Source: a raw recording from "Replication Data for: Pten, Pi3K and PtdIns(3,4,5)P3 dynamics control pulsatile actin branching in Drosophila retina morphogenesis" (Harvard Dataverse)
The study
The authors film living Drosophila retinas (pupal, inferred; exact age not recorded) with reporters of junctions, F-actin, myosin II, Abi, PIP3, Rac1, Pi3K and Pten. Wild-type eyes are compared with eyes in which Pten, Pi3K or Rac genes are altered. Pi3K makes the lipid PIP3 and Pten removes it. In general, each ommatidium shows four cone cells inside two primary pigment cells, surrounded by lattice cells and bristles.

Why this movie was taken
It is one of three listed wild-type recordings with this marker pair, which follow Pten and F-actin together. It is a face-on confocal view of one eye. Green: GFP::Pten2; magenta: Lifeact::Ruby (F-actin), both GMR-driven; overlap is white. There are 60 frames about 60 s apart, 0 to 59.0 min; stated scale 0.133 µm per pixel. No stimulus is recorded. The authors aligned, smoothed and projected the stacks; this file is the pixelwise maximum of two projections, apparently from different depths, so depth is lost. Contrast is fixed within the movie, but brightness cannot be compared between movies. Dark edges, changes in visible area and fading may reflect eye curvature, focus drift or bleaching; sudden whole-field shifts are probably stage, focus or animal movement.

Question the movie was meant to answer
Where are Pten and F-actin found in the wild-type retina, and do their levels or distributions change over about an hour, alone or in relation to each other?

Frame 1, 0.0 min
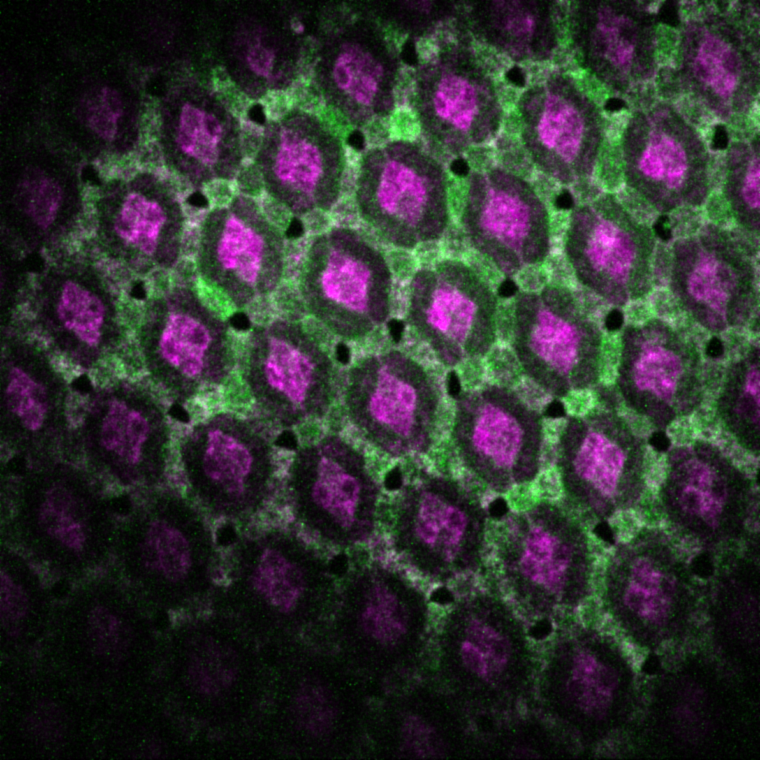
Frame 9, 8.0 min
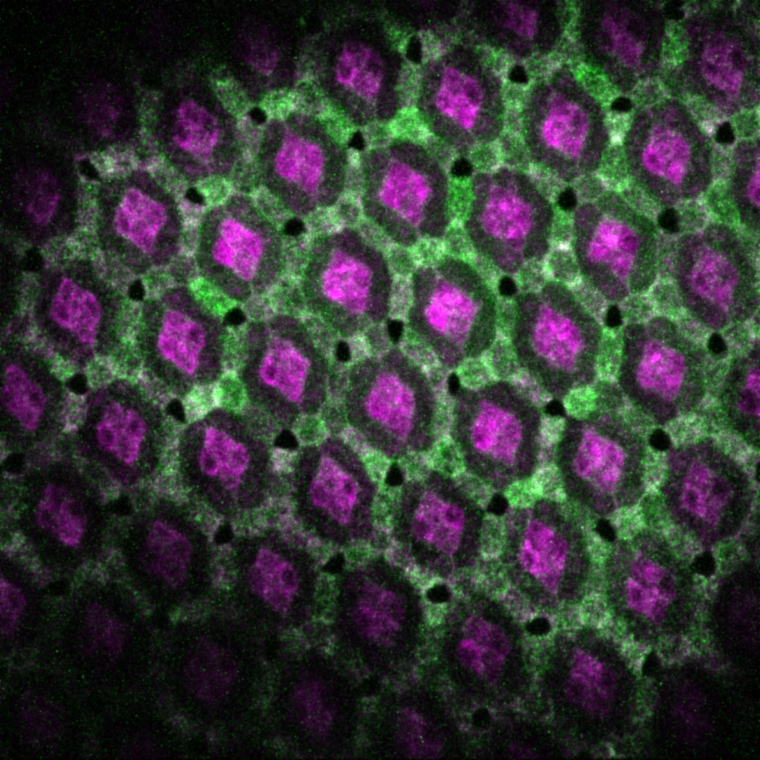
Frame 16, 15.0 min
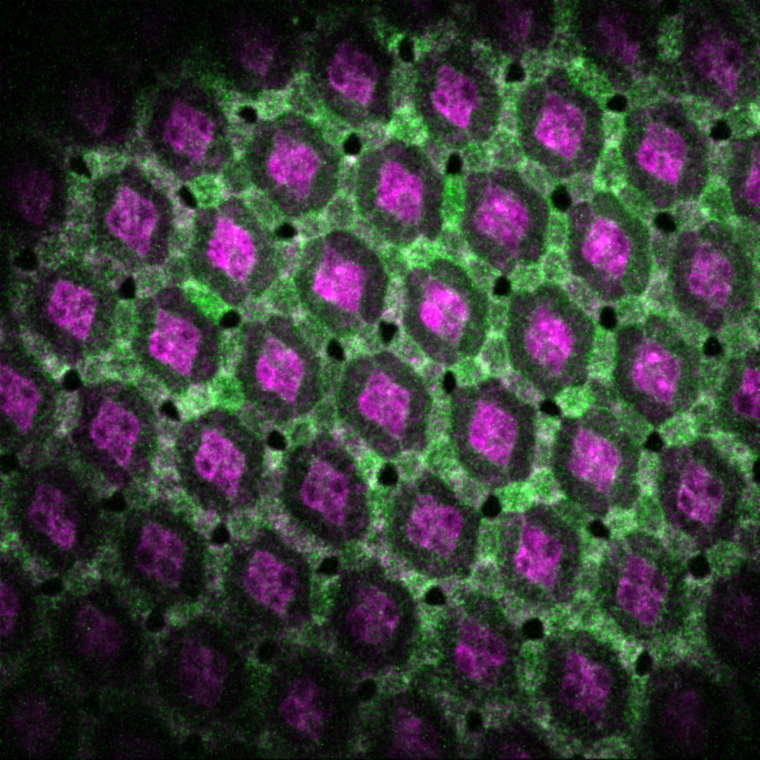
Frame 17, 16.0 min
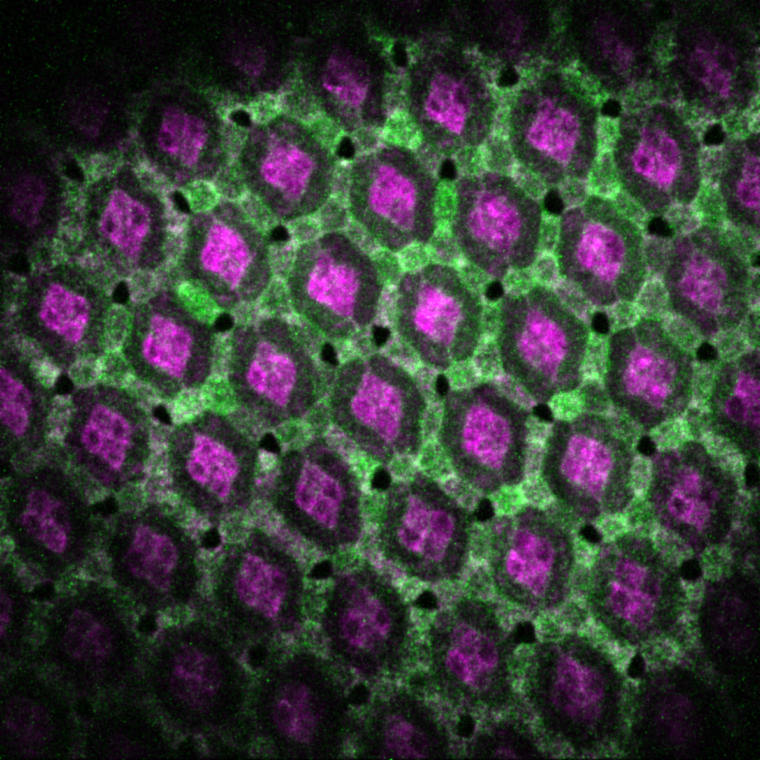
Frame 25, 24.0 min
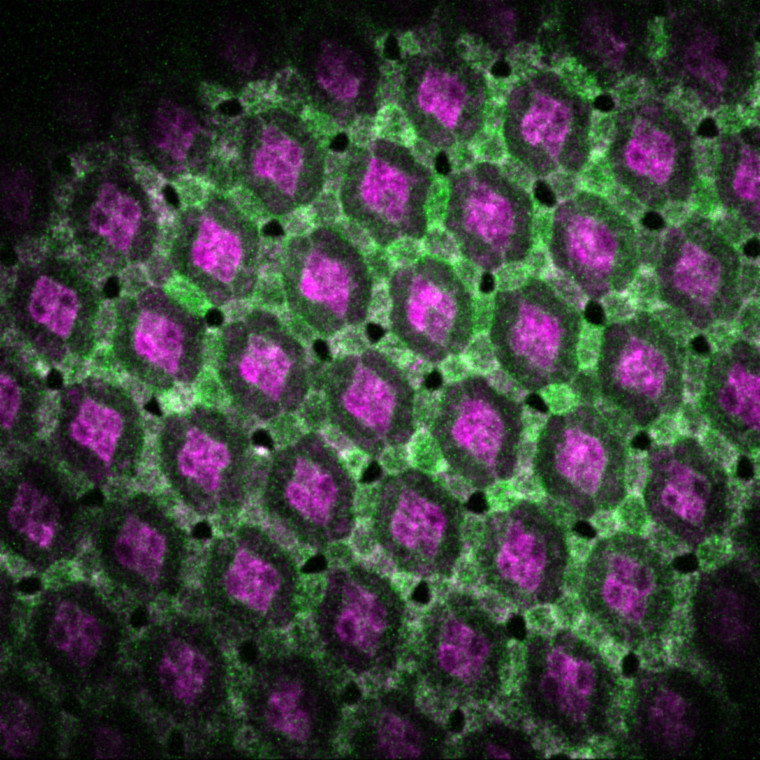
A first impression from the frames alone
Disappearing bristle-side lattice cells are Pten-rich before F-actin peaks. Seen: three small profiles, about 2-3 µm long, shrink one way against a bristle and vanish at about 23-24, 36-37 and 50 min. GFP::Pten is already high while the profile is broad, and Lifeact climbs mainly as it compacts. The neighbouring lattice cell then reaches the bristle. Known: surplus lattice cells are removed by apoptosis at pupal stages. Inference: Pten may mark or help cells losing apical area, or crowding of material into less surface may raise the signal. Crowding alone should raise both reporters together, so the different timing deserves measurement.

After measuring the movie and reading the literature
Vanishing eye cells: Pten fades before actin
In 13 small cells that shrink and vanish beside bristles in three films of the developing fly eye, the actin signal peaked after the Pten signal every time and outlasted it in 11, an order that the geometry of a shrinking cell could produce without any action by Pten.

What could not be tested comes first: there is no neutral fluorescent protein, death marker, PIP3 reporter or depth, so the cause of disappearance and any role for Pten are inferred.

The fly eye makes too many lattice cells and removes the surplus. The first reader saw three small bristle-side cells vanish, Pten-rich before F-actin peaked. All three are real: each shrinks to a dot at about 24, 37 and 50 min and is replaced by neighbouring tissue. The other two wild-type recordings show at least eleven more.

In 13 quantified events, Lifeact peaked after Pten in 13 and Pten fell to half first in 11, with one tie and one reversal (the reversal is site C). Measuring each channel at its own peak gave the same counts; other thresholds gave 9 to 12 of 13. In 247 non-event windows beside the same or other bristles the order was even (101 later, 116 earlier), so drift or bleaching is not the cause.

Several results narrow the claim. Lifeact is already unusually high in the broad cell in 9 of 9 testable events, Pten in 7 of 9, so early Pten alone does not mark these cells. Green often saturates; only four events are nearly unclipped, and they keep the order with at most one tie. Integrated signal in a fixed window gave Lifeact an earlier peak in two of the three main events. Some Pten-bright cells persist. Events were chosen by eye.

The first reader held that crowding should raise both signals together. A simulated shrinking cell, filled by one reporter and rimmed by the other, then blurred, shows the filling signal fading first and the rim peaking late: the observed order without Pten moving. Most measured actin peaks exceed the simulated one, and in cell B total Lifeact persists while Pten drops about sevenfold, so extra actin is likely in some events; in C the totals fall together. The pixelwise maximum over two depths could also contribute, since the channels may come from different planes.

Best reading: ordinary pruning, with a cytosolic reporter diluted out of view before cortical actin converges. Pruning itself is known (nearest opened paper PMC2895643), as is actin at extruding cells. Possibly new is only the Pten-actin signal order through lattice-cell disappearance; the source paper could not be read. A neutral GMR-driven GFP, a PIP3 reporter and unclipped stacks would decide.

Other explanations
1. Pten specifically accumulates in, or drives removal of, these cells (about 10%). For: Pten at or above the 88th control percentile 16-20 min ahead in 7/9 events. Against: 2/9 are ordinary, Lifeact is high in 9/9, Pten-bright cells persist all hour, and both reporters are GMR-driven overexpression.

2. Active loss of Pten from the apex late (about 12%). For: Pten half-fall first in 11/13. Against: dilution of a small cytosolic profile below resolution gives the same order.

3. Projection effect (about 10% as the sole cause of the order). Each pixel is the maximum over two depths, per channel, so green and magenta may come from different planes; a cell sinking out of the slab could lose cytosolic green before apical actin. Not testable without stacks.

4. Drift, bleaching or global focus (below 3%). Non-event windows at the same bristles show no order (101 later, 116 earlier).

5. Saturation (below 10%). Can shift Pten peak time; does not explain most half-falls, but only 4 events are nearly unclipped.

6. Live sinking or intercalation instead of death (about 10%).

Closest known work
Nearest opened: PMC2895643 (passages). Surplus lattice cells are pruned by programmed death between about 21 and 30 h after pupariation. Same: lattice cells disappear. Differs, and left as possibly new: Pten and F-actin signal order through disappearance.

PMC1950886 (passages): surplus interommatidial cells die by apoptosis; no Pten or actin timing in the passages read.

PMC7810754 (passages): Lifeact in apoptotic extrusion of MDCK cells; apical actin cables become uniform late, with Rac-dependent lamellipodia. Same: actin at a closing site. Differs: mammalian culture, no Pten in the passages read.

PMC6203803 (abstract only): PTEN-PIP3 mutual inhibition in motile cells; conceptual parallel.

PMC5520696 (abstract only): programmed extrusion of Drosophila polar cells; other tissue.

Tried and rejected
Area thresholds after disappearance pick up neighbouring texture and were ignored. Window-integrated Lifeact peaked early in two of three main events (B at 12 min, C at 10 min, before Pten at 18 and 34; A at 14 against 13), which goes against the order; this window is noisy and includes neighbours, so peak-disc signal was preferred, but the disagreement stands. Peak times alone are weak because green clips, so half-fall times were added. Pten level alone as a mark of removal was rejected: 2/9 events ordinary, and Pten-bright cells persist. The first tracking run failed and was replaced. The eleventh event in other movies was left out because brightness drops near its end.

